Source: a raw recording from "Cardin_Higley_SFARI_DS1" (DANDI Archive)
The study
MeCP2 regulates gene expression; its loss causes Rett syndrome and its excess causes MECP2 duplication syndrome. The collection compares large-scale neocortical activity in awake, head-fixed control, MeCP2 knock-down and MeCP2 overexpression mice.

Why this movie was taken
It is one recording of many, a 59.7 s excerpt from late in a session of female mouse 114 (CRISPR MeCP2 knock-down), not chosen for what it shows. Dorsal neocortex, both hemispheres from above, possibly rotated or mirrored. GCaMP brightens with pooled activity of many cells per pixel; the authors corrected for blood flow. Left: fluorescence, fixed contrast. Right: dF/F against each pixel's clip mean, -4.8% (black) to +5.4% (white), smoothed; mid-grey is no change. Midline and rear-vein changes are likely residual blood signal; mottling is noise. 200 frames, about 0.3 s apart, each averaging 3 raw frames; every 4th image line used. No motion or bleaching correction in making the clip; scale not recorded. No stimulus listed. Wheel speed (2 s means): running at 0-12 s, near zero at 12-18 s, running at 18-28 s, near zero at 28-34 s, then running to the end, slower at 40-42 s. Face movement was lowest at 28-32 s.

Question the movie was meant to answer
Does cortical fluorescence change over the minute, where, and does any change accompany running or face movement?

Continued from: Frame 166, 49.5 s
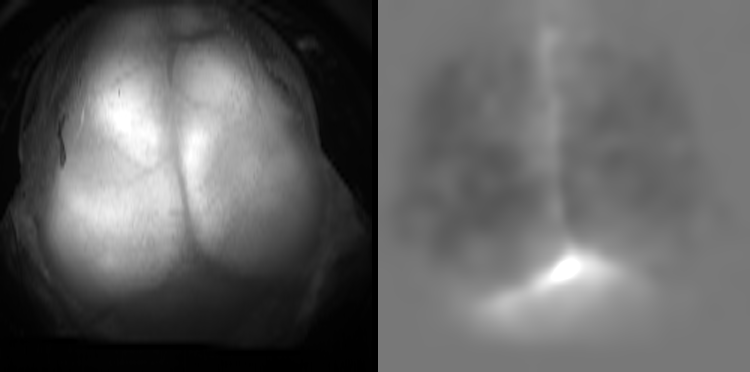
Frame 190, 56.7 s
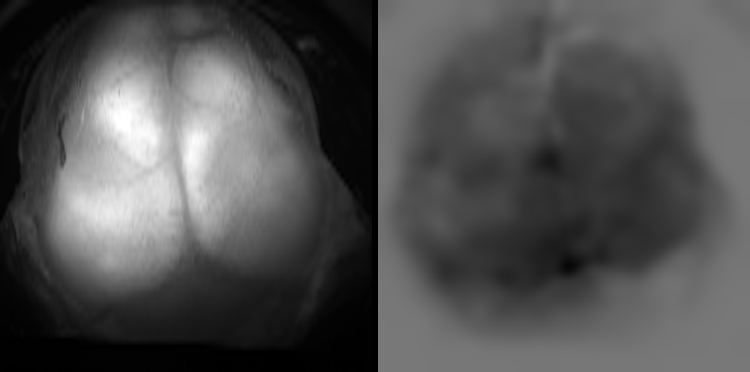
Neurons across both hemispheres probably stay close to their average for several seconds, then cortical signal falls abruptly, with running still recorded. Cortex lies about 0.3% below average through 56.1 s, with brief dips to about 1% below at 52.8 and 54.6 s. It is 0.7% below at 56.4 s and 2.2% below at 56.7 s, as low as in the stillest pause and lower posteriorly, at nearly 3%, including the frontal areas that earlier dips often spared. Bleaching is too slow to explain this step. A fall in shared drive could, since face movement and speed are recorded somewhat lower around this time, but so broad a drop, spilling past one lateral edge and behind the cortex, also fits a blood-volume rise. No new running increase is recorded, so dilation following faster running is not an obvious cause.

The confluence is at or beyond the top of the scale for most of 49.8-54.3 s while cortex barely changes. Its sudden falls at 52.8 and 54.6 s, however, come with the brief cortical dips, and it flips from excess to deep deficit in the same 0.3 s as the final fall. The front edge swings from deficit at 53.1 s to excess at 55.5 s, favouring blood redistribution, so neuronal quieting is only part of the likely explanation.

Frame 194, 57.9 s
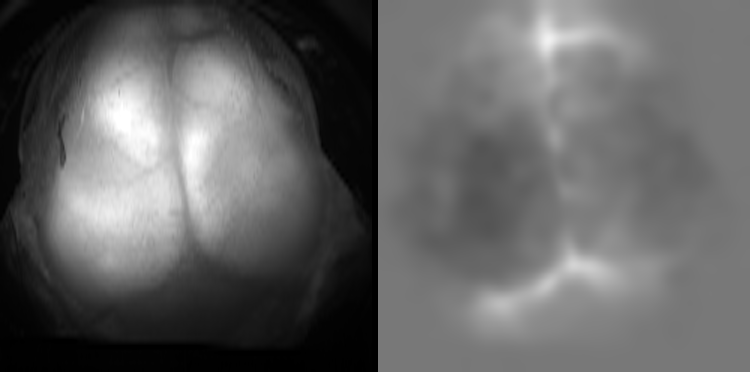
Neurons across both hemispheres may have passed through a brief shared lull, because the deep dip ends almost as quickly as it began while running is still recorded. Cortex sinks to about 3% below average at 57.0 s, deeper than in the still pause, has barely moved by 57.3 s, then climbs to 1.9% below at 57.6 s and 0.3% below by 57.9 s, when frontal cortex is already above average. Middle cortex in one hemisphere lags at about 1-1.5% below, so recovery is less symmetrical than the fall. Returning shared drive could lift the signal this way, but so fast a rebound makes a sustained arousal collapse unlikely.

The veins swing further: the confluence and a midline spot reach the floor at 57.0 s, the confluence eases at 57.3 s, then passes the top of the scale by 57.6 s. By 57.9 s that flare has weakened and the front sagittal sinus and its side branch have brightened. Most of the cortical climb comes with or just after this flip, so a blood shift could drive much of it. The lagging middle patch lies away from the large veins, so its slower recovery is more likely a tissue signal.

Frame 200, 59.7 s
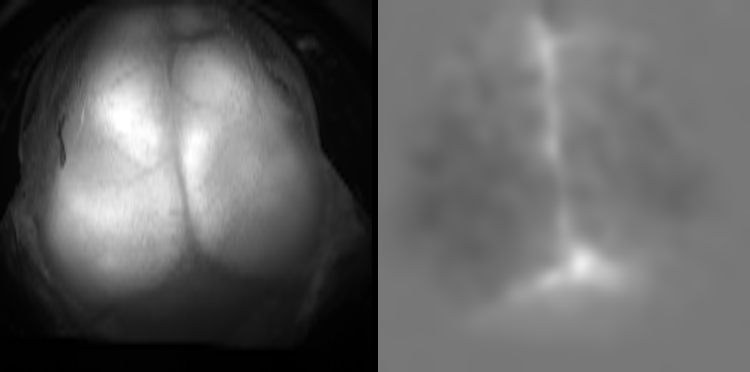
Neurons across both hemispheres end the clip without settling at one level, since cortical signal rises and falls about once more in under two seconds while running is still recorded. Cortex reaches about 0.5% above average by 58.2 s, with the lagging middle patch back at average, sinks to about 0.9% below by 59.4 s, deepest laterally at about 1.4%, then recovers almost to average by 59.7 s. Brief changes in shared drive could contribute. However, the sagittal sinus brightens with the cortex at 58.2 s and again at 59.7 s, and the confluence turns patchy from 58.8 s, so blood signal probably explains part of these swings.

Over the minute, cortex was bright during early running, dim longest in the stillest pause, and dipped deepest, though only for about a second, during later running. Because the level also drifted downward, wheel and face movement do not predict it directly; with that drift removed, frontal and middle cortex follow both moderately. The front sagittal sinus follows them as closely, so blood signal could carry the link, and one knock-down mouse cannot show whether MeCP2 matters.

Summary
Cortical neurons take in calcium when they fire, so GCaMP reports pooled activity, while arousal and movement-related inputs can raise or lower many areas together. Here the two hemispheres mostly changed together. During early running, cortex swung between about 0.3 and 2.5% above its one-minute average, peaking at 4.5 and 10.5 s. After the stop at 12 s it was weaker and patchier. It rose at 17.1 s and again to about 3% at 18.9 s, as running restarted amid a venous flare. Swings of about two seconds continued, and in the still pause cortex stayed dim for over five seconds, reaching 2.2% below average, most in paired middle patches. Later running brought short dips near 37, 41 and 44 s, and the deepest, about 3%, at 57.0 s. The large veins changed most, often reversing within 0.3 s. Many abrupt cortical steps coincided with venous ones, so lulls and surges are probably part neuronal, part blood signal. Vessel outlines stayed in register, so sideways brain movement explains little.

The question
The movie answers this partly. Fluorescence clearly changes, across the cortex and, more strongly, along the sagittal sinus and venous confluence (16.8 and 30.3 s). In 2 s averages the cortex as a whole is unrelated to wheel speed (r about 0) and barely to face movement (0.1), because its level drifts down by about 2.5% over the minute: the fastest running, near 48 s, came with slightly dim cortex. With the drift removed, frontal and middle cortex follow both moderately (r about 0.6-0.7), lateral and posterior cortex weakly. Two sharp dips (41.1 and 57.0 s) fell in slower seconds with less face movement. Wheel and face rise and fall together, so they cannot be separated. The front sagittal sinus tracks them as closely (r about 0.7), and no link with face movement remains in the cortex once that vein is accounted for, so blood may carry it. In other mice cortical activation is widespread as spontaneous running starts and diminishes in steady walking (PMC10120783), which fits unremarkable levels mid-run. One animal with few transitions cannot show an effect of MeCP2.

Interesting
1. The front sagittal sinus darkens after the stop at 28 s and brightens at the 34 s restart, while the confluence shows no such relation and sometimes moves oppositely (20.1, 30.3 and 42.0 s). The front sinus follows running in another recording of this mouse and in a control mouse. Large draining veins lose blood early in locomotion in other mice (PMC11931294), which would brighten the sinus. I am fairly sure this is mainly vascular, though medial frontal cortex may add signal. The calcium-insensitive channel would test it.

2. Paired patches in middle cortex, probably limb or trunk sensorimotor areas, dimmed most during the still pause (29.4-32.1 s), but not in the running dips near 36 s. Similar patches dim at rest in the control recording, so they do not require MeCP2 loss. They may lose movement-related drive. Confidence is moderate for the pattern and low for the cause, because the front sinus darkened alongside. Atlas registration and repeated pauses would help.

3. Posterior cortex, probably visual, brightened near both recorded restarts (17.1 and 33.9 s). Only the first clearly precedes its 2 s speed bin; by the second the mouse may already have been moving. A control recording shows a similar posterior rise at a restart. Confidence that it leads locomotion is low. Aligning many restarts to raw wheel, face and pupil traces would test this.

